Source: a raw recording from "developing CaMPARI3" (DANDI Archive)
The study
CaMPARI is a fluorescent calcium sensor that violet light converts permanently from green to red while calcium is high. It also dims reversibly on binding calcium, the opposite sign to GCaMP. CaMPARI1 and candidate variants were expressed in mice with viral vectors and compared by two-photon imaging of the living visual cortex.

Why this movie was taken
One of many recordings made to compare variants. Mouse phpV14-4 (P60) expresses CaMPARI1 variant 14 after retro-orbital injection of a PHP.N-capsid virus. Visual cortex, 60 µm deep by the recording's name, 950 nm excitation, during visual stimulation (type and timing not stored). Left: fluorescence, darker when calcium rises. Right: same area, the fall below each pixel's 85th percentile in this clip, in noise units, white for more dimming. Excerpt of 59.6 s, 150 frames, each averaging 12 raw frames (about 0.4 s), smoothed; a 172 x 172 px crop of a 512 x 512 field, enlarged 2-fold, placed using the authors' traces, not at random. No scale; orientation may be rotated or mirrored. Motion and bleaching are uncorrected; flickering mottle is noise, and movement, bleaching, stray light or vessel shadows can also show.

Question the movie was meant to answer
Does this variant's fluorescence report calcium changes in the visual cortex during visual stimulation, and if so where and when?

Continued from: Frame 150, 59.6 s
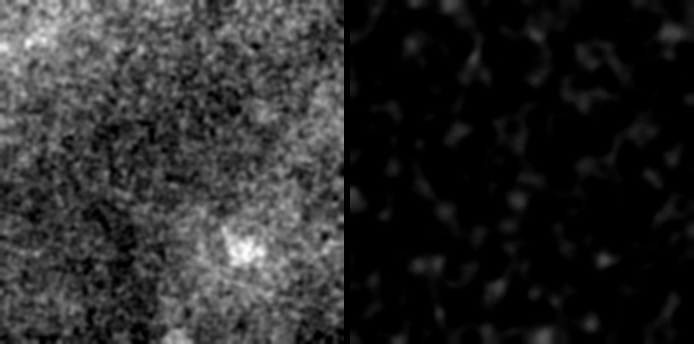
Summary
At 60 µm, probably in layer 1, tuft dendrites of deeper neurons mingle with axons. Firing or synaptic input lets calcium in through voltage-gated channels and NMDA receptors, and pumps and exchangers then remove it. Variant 14 should therefore dim and recover with activity.

The labelled neuropil repeatedly dimmed together by about 3 to 7%, allowing for an estimated detector offset. The main falls were deepest near 5.6, 13.6, 23.2, 30.4, 39.2, 48.0 and 54.8 s, with shallower dips between. Spacing averaged about 8 s. Over the whole clip, brighter tissue lost more light than the dark zone, roughly in proportion to its fluorescence, so a uniform change in stray light does not explain the pattern. No single process stood out.

The compact bright structure, perhaps a small soma or thick dendrite, behaved differently. It lost about 14% between 26.4 and 28.0 s, while the tissue around it was initially near its brightest. Relative to the neuropil it had recovered most of this by 30.4 s; full recovery came by about 33 s, delayed by the widespread dimming near 30.4 s. Fast calcium entry and slower clearance fit this course. It dimmed again by about 8% at 39.2 s, but only as much as its surroundings. The tissue stayed in register throughout, so sideways movement is not the cause; a local depth change is not excluded.

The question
The movie answers this only partly. The best candidate calcium signal is the compact bright structure's dimming at 27.6 to 28.0 s. Its confinement to a labelled structure, fast-on, slower-off course and size, similar to the median of about 10% reported for visually driven CaMPARI1 cell bodies (PMC9871923), suggest that variant 14 can report calcium there. It is a single event and did not coincide with a widespread episode. The neuropil's 8 s rhythm is a candidate visual response: an established protocol for this cortex alternates 4 s of grey screen and 4 s of grating over 320 s (PMC4846379), close to the full length of this recording. That this protocol was used here is a guess. Even if so, gratings dim calcium-insensitive GFP in this cortex, largely through vessel widening (PMC12119086), so the rhythm would show a stimulus-linked change without proving calcium.

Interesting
1. The compact structure dimmed once, when diffuse dimming was slight. This could be a spike burst in a layer 1 interneuron or a local dendritic calcium event. I am confident the dimming is real and moderately confident that it is calcium. A calcium-insensitive second fluorophore and a z-stack would test its cause and identity.

2. The diffuse episodes recurred about every 8 s, more strongly than slow random fluctuation would predict. A recording of variant 15 in another mouse shows a stronger 8 s cycle, whereas three others of variant 14 show no clear one. Stimulus-locked vessel widening, shared neuropil calcium and spontaneous vasomotion could each contribute. I am moderately confident of the rhythm, not of its cause. Stimulus times, labelled plasma and a GFP control could separate these.

3. The central dark zone persisted through the minute and dimmed by about the same fraction as brighter neuropil, so it still contains or receives sensor fluorescence. It could be a surface vessel's shadow or neuropil with few transduced neurons. I am confident it persists, but not of its cause. A vessel label and imaging above and below this plane would distinguish them.

